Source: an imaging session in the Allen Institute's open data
# Gaze shifts which cells answer, and stopping turns them down: visual cortex in a running mouse

Show a mouse the same picture forty times and its visual cortex answers differently each time. In this mouse, part of that apparent noise follows two plain movements. The eye drifts and jumps by a few degrees, and each position hands the picture to a partly different set of neurons. And the animal, which runs most of the time, brakes at most picture changes and at some repeats. Responses dip after a stop, and after a stop to drink they fall by more than half.

The braking also exposes something that the task score hides. The mouse was marked wrong on nearly half of the picture changes. Yet its cortex signalled those changes at full strength, and on most of them its legs reacted within a third of a second.

## The circuit and the experiment

Primary visual cortex receives the retina's signals by way of the thalamus. Its excitatory cells in layer 2/3 each respond to particular patterns in a small patch of the visual field and pass the result to higher visual areas. Local inhibitory cells and inputs that report the animal's state regulate how readily they fire.

This Allen Institute session followed 386 of these excitatory cells, 175 µm deep in a patch about 350 by 400 µm, in a seven-month-old male mouse. The cells made GCaMP6s, a slow indicator that brightens with the calcium that enters during spiking. An "event" below is a sudden brightening of a cell body, after the glow of surrounding fibres has been removed. Events probably reflect mainly bursts, so counts of active cells are lower limits.

The mouse was head-fixed on a running disc. For an hour, one of eight natural pictures flashed for 250 ms every 750 ms, repeating until another replaced it. A lick 150 to 750 ms after a change earned water, and a premature lick postponed the change. Occasionally a flash was omitted. Grey screen came before and after the task, and a short film came last. The mouse had learned the task with other pictures, and this was only its second session with these eight.

It ran for 77% of the hour, typically at 24 cm/s. Premature licks cut short 553 of its 774 trials. It licked in time for 99 of 190 changes (hits), missed 91, and licked on 5 of 26 sham changes, when the picture stayed the same. Measurements below come from this one session, and other work is named where it is used.

## 1. Each picture calls on a few scattered cells

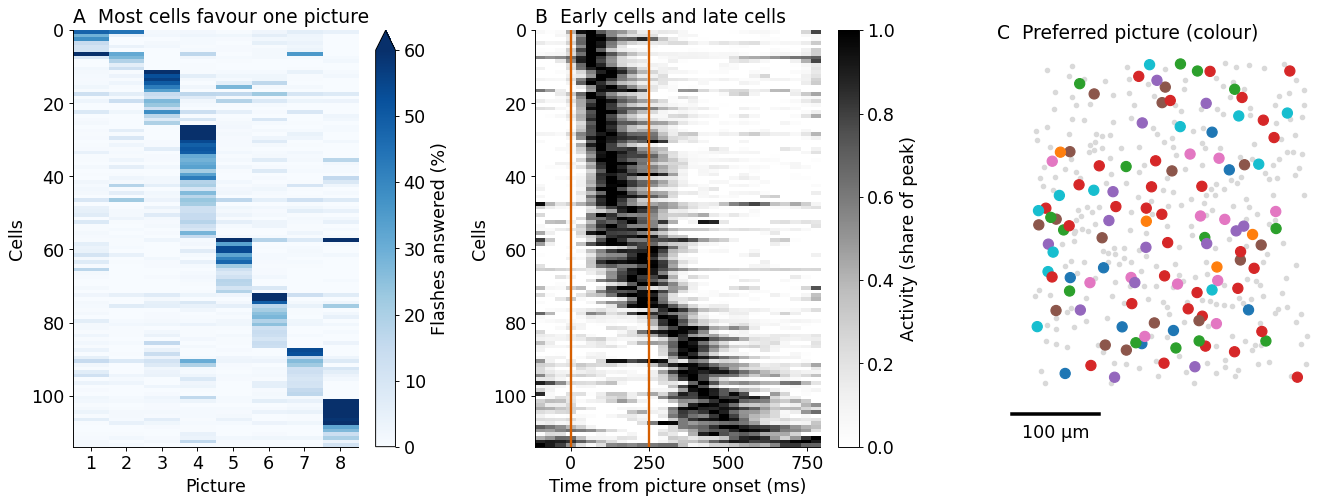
The layer was very quiet. The median cell produced about one event a minute during the task, and the busiest tenth of cells produced 45% of all events. A typical event brightened a cell by 20%, while the largest one in a hundred exceeded 100%. Each flash and the gap after it drew events from about 9 cells, or 2.3% of the population, ranging from 5 for the weakest picture to 16 for the strongest.

Preferences were common and dependable responses were rare. Of the 386 cells, 314 distinguished among the pictures better than chance. Only 114 answered more than a tenth of the flashes of their best picture; these are the "responsive cells" of the sections below (panel A). Just 21 answered more than half. Even so, the population's activity identified the picture on 96% of held-out flashes, against 12% with shuffled labels.

The responsive cells also divided up time (panel B). Fifty-two peaked within about 130 ms of picture onset, 26 between then and 300 ms, and 36 only after the picture had gone. Each kept its timing across separate sets of trials (rank correlation 0.94). The late cells may be responding to the picture's disappearance.

Neighbours were no more alike in their preferences than distant cells (panel C). Two selective cells shared a favourite picture 14 to 15% of the time at every separation, as chance predicts. With the shared glow removed, their flash-to-flash fluctuations correlated at only about 0.006 beyond 40 µm. The value rose to 0.05 within 20 µm, where light spilling between cells could account for it.

Some silence was specific to the stimulus. Cells that followed the closing film reliably made up 13% of the responsive cells and 13% of the rest, and they included 20 of the 122 cells that had been almost mute during the task. The likely mechanism is narrow tuning combined with a high firing threshold, so that a cell bursts only when the right feature lands in the right place. Sparse but reliable coding of natural pictures is known in this area (Yoshida and Ohki, 2020, Nature Communications).

## 2. A few degrees of gaze shift which cells answer

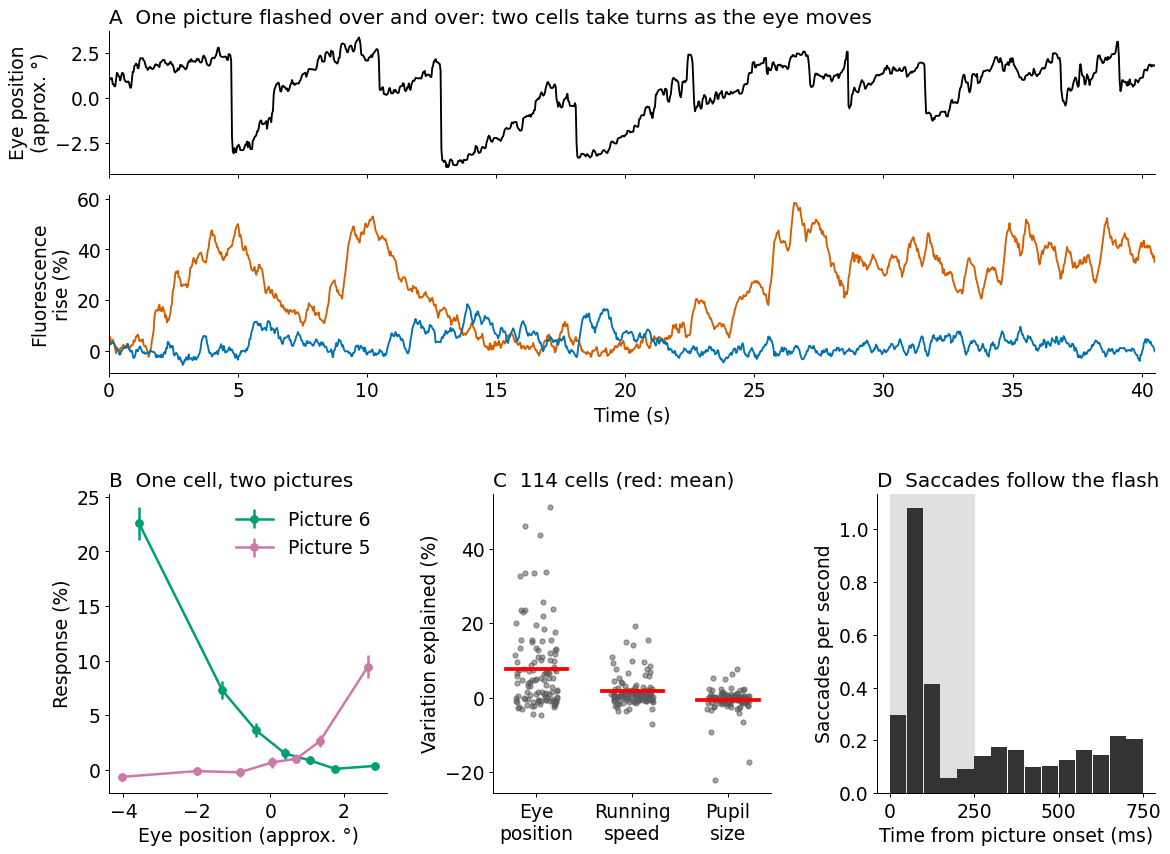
If the right feature must land in the right place, eye position should matter, and it did. The eye moved in a horizontal sawtooth. It crept one way for a few seconds and then jumped back in a saccade, about 14 times a minute, with 88% of the jumps in the same direction. A typical jump was about 3°, and the eye spent nine-tenths of its time within a range of about 7°. These angles rest on an assumed eye size and may be underestimates.

Of the 114 responsive cells, 74 changed their response to the same picture with eye position, after allowing for running, pupil size, brain movement and time in the session. Forty-five favoured the side the eye jumped to, and 29 the side it crept towards. Panel A shows an especially clear pair. Averaged over all 114, a cell answered 40% of flashes with the eye on its favoured side and 23% with the eye roughly 5° away, in trials not used to choose the side.

Eye position was the best behavioural predictor of a cell's response (panel C). On held-out trials it explained 7.7% of the flash-to-flash variance on average, more than 10% in 33 cells, and 40% or more in the most sensitive. Running speed explained 1.7%. Pupil size and sideways brain movement added nothing, although a mouse that runs so much offers only a narrow range of arousal. Slow drift in the recording cannot be the cause, because in 68 of the 74 cells the response stepped in the expected direction across single saccades.

The probable mechanism is that the picture slides across each cell's receptive field, the patch of retina it listens to. The alternative is a signal about eye position that scales a cell's response to everything. That predicts the same favoured side for every picture. But among 96 cells in the whole population that were sensitive to gaze for at least two pictures, 33 favoured opposite sides for different pictures (panel B). The other 63 are compatible with either account.

Gaze also made cells look coupled. Gaze-sensitive cells that shared a picture and a favoured side fluctuated together, with a correlation of 0.18, which fell to about 0.1 once eye position was accounted for. Those favouring opposite sides were anticorrelated at −0.08, and this disappeared. Part of what could pass for mutual excitation or competition in the circuit was probably a moving retinal image.

The population therefore carried both the picture and the eye's place on it. Its activity predicted eye position on held-out trials, with correlations of 0.64 to 0.84 across the eight pictures. A picture's pattern, learned at one extreme of gaze, still identified it at the other on 79 to 90% of flashes.

## 3. Saccades keep time with the flashes

The saccades were not randomly timed (panel D above). Half of them, 51%, fell in the first 150 ms after a picture appeared, a window that makes up a fifth of the cycle. They clustered at roughly 80 ms. They were real shifts of the eye, since 88% of the displacement remained 0.7 s later, as it did for other saccades. For the first two seconds of drinking, saccades fell to about 2 a minute; they then resumed while the mouse was still licking.

The locking is unexpected. In untrained head-fixed mice, touch and sound evoked saccades but a simple light did not (Zahler and colleagues, 2021, eLife). In passively viewing mice, saccade frequency depended little on the stimulus (King and colleagues, 2023, eNeuro). Here too the overall rate was similar on the opening grey screen, at 11 a minute, so the flashes mainly changed when saccades happened.

Omissions point to the picture as the trigger, rather than anticipation of the rhythm. Between 50 and 125 ms, saccades followed 7% of real flashes and under 3% of omitted ones. With the mouse running, they followed 9% of real flashes and just 1 of 101 omissions. One guess is that a flash releases, through the superior colliculus, a resetting movement that was already due.

## 4. A change draws in weakly driven cells

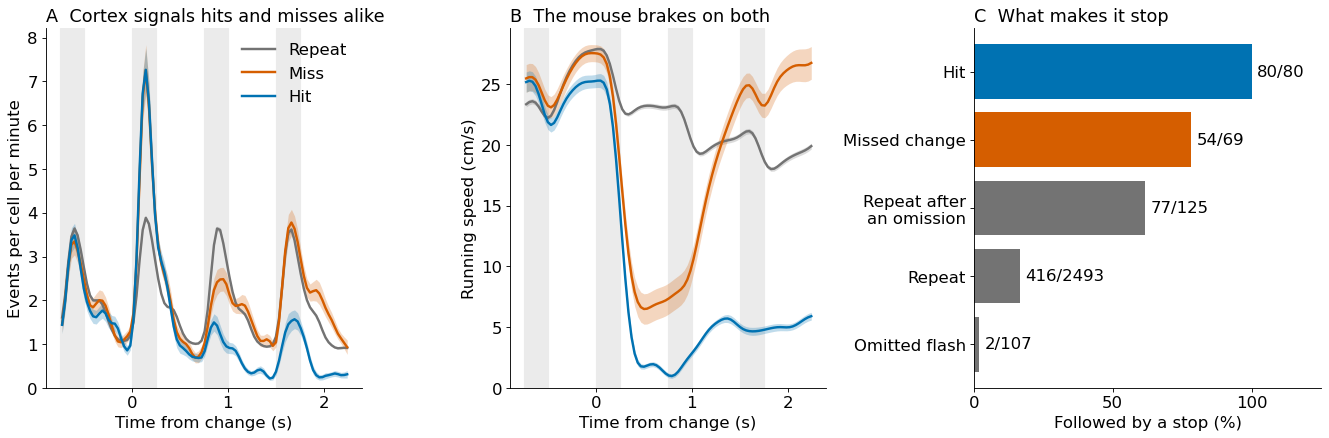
A new picture activated 10.6 cells in its first 400 ms, against 6.7 for a repeat (panel A shows the time course). For the same picture, with the mouse running in both cases, that is a 1.6-fold increase.

The fringe of each picture's group grew fastest. Cells that answered under 2% of a picture's repeats became 2.4 times as likely to fire when it was new, and supplied about 40% of the extra responses. Cells that answered more than a quarter of repeats became only 1.14 times as likely, partly because they had less room to rise. Timing mattered too. When changes and repeats were matched for braking, the early cells responded 1.6 times as strongly to a change, while the late cells showed little or no enhancement.

The excess was brief. After a missed change the response was near its steady level by the fourth flash, and it stayed close to that level for thirty or more repeats. An omitted flash left the layer quieter and clearly excited only three cells. All three were among the busiest on plain grey screen, so pictures may simply suppress them. The picture that returned after the longer gap recruited 23% more cells than usual.

The mouse behaved in step with this. It stopped after only 2% of omissions, but after 62% of the pictures that followed them, compared with 17% of ordinary repeats (panel C). A picture that had been absent for 1.25 s was often treated as new.

These results fit synapses that weaken with use and recover over seconds, so that fresh input pushes marginal cells over threshold. A model built on such synaptic depression reproduces false responses after omissions in this task (Hu and colleagues, 2021, PLoS Computational Biology). Inhibition that builds with repetition could do the same, and it was not measured here.

## 5. Most missed changes still made the mouse brake

Hits and misses looked alike in this cortex. The number of cells recruited on hits was 1.00 times that on misses (95% interval 0.90 to 1.12). The activity pattern identified the new picture on all 91 misses, and it predicted the outcome no better than a coin toss, scoring 0.53 where 0.5 is chance. The dataset's standard activity estimates do show 42% more activity on hits. That appears to be an artefact of a sliding baseline pulled down by the lull after reward, because the unadjusted fluorescence peaks were nearly equal.

The legs showed that the signal had usually got through (panel B above). Among changes that arrived while it was running, the mouse braked to below 5 cm/s on all 80 hits and on 54 of 69 misses. It did so on only 6 of 23 sham changes, so good timing alone does not explain it. Speed had halved by 290 ms on hits and by 300 ms on those misses.

What failed was the lick. Even on hits it came late, at a median of 580 ms. On half of the 54 braked misses it came at or just after the deadline, and on the other half no lick was registered. Judged by its legs, the running mouse reacted to 90% of changes, whereas its overall score was 52%. A plausible reading is that stopping and licking are successive steps, and that the second was slow or needed more certainty. The bottleneck seems to lie downstream of these cells.

## 6. Responses fall after a stop, and further during drinking

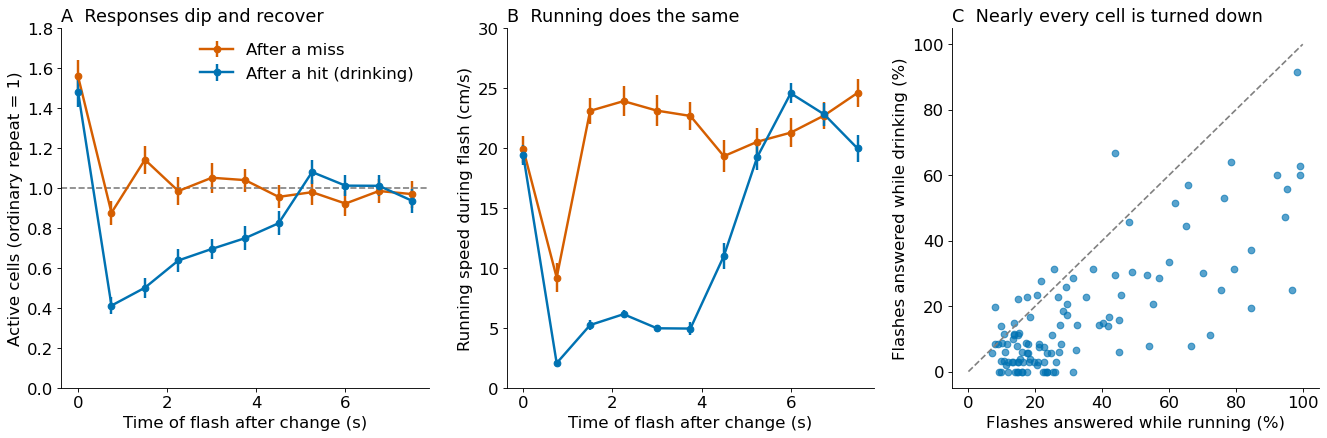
The first repeat after a hit activated only 41% of the usual number of cells. The response climbed back over about five seconds, reaching normal as the mouse finished drinking and ran again (panels A and B). After a miss, the same sequence of flashes produced a shallow dip to 88% that lasted one flash, as did the stop. Adaptation to the new picture therefore cannot explain the deep trough.

The suppression was broad. Early in drinking, 103 of the 114 responsive cells answered their best picture less often, and the average fell from 33% of flashes to 17% (panel C). The population identified the picture on 79% of those flashes, against 99% during running.

Stops without any change or reward had a smaller effect. When the mouse braked mistakenly at a repeat, usually licking too, the next flash recruited 79% of the usual number of cells, and the one after was back to normal. The effect set in quickly. On the very flash that prompted the stop, early cells responded about normally while late cells fell to 62%. Speed was not the whole explanation, however. With the mouse nearly stationary, flashes recruited 65% of the usual number during a brief stop, 62% during longer rests and 38% during drinking.

The brain shifted about 3.5 µm when the mouse drank, and cells dimmed by about 4%. That seems far too little to halve the responses of nearly all of them, although movement in depth was not measured. The pupil was a poor guide. It narrowed by only 1.3% in the seconds after a hit and widened by 2.2% after a miss.

Running is known to amplify visual responses in this area. One proposed route runs through VIP interneurons, which inhibit other inhibitory cells, although recordings during visual stimulation show that this account is incomplete (Pakan and colleagues, 2016, eLife). Withdrawal of such a running signal probably explains the brief dips. The deeper fall during drinking may reflect reward, sustained licking or a lapse of attention, which this task cannot separate.

## 7. Pooled activity signals changes but does not foretell mistakes

Since changes recruit extra cells, a downstream circuit might detect them by waiting for total activity to cross a threshold. Counting the cells in this patch would serve poorly. A change to the weakest picture activated about 6 cells, and a mere repeat of the strongest about 12. Yet the running mouse braked for 86% of changes to that weakest picture.

A wider sum would do better. The surrounding glow pools the axons and dendrites of many more neurons. Between 100 and 200 ms it rose two to three times as much for a change as for a repeat, and its size alone separated the two with a score of 0.89 across all eight pictures. Pictures that followed an omission fell in between, as did the mouse's tendency to stop for them.

Mistaken stops, however, were not preceded by a surge. Between 100 and 200 ms after a repeat, the cells' activity was the same whether or not the mouse went on to brake (ratio 0.98), and the glow nearly so. At that moment the cells' pattern already separated changes from repeats with a score of 0.78, but it separated mistaken stops from continued running at only 0.54. Activity between 200 and 400 ms was 17% higher on mistaken stops, but by then the mouse was braking and the brain was moving.

Saccades raised activity without clearly fooling the animal. A saccade during the grey gap made the next repeat recruit 9% more cells, presumably by moving the picture onto less adapted inputs. Mistaken stops hardly changed, at 20% against 18%. Saccades at picture onset did go with more stops, 28% against 17%, but those could be the beginning of the same action.

A threshold on widely pooled activity is therefore a plausible change detector, and the mistakes may be guesses that arise elsewhere. Whatever reads this layer has to recognise a new picture in a signal whose membership shifts with gaze and whose strength drops with stopping. One session in one stop-and-go animal cannot show how that is done, or whether these habits fade as the pictures become familiar.

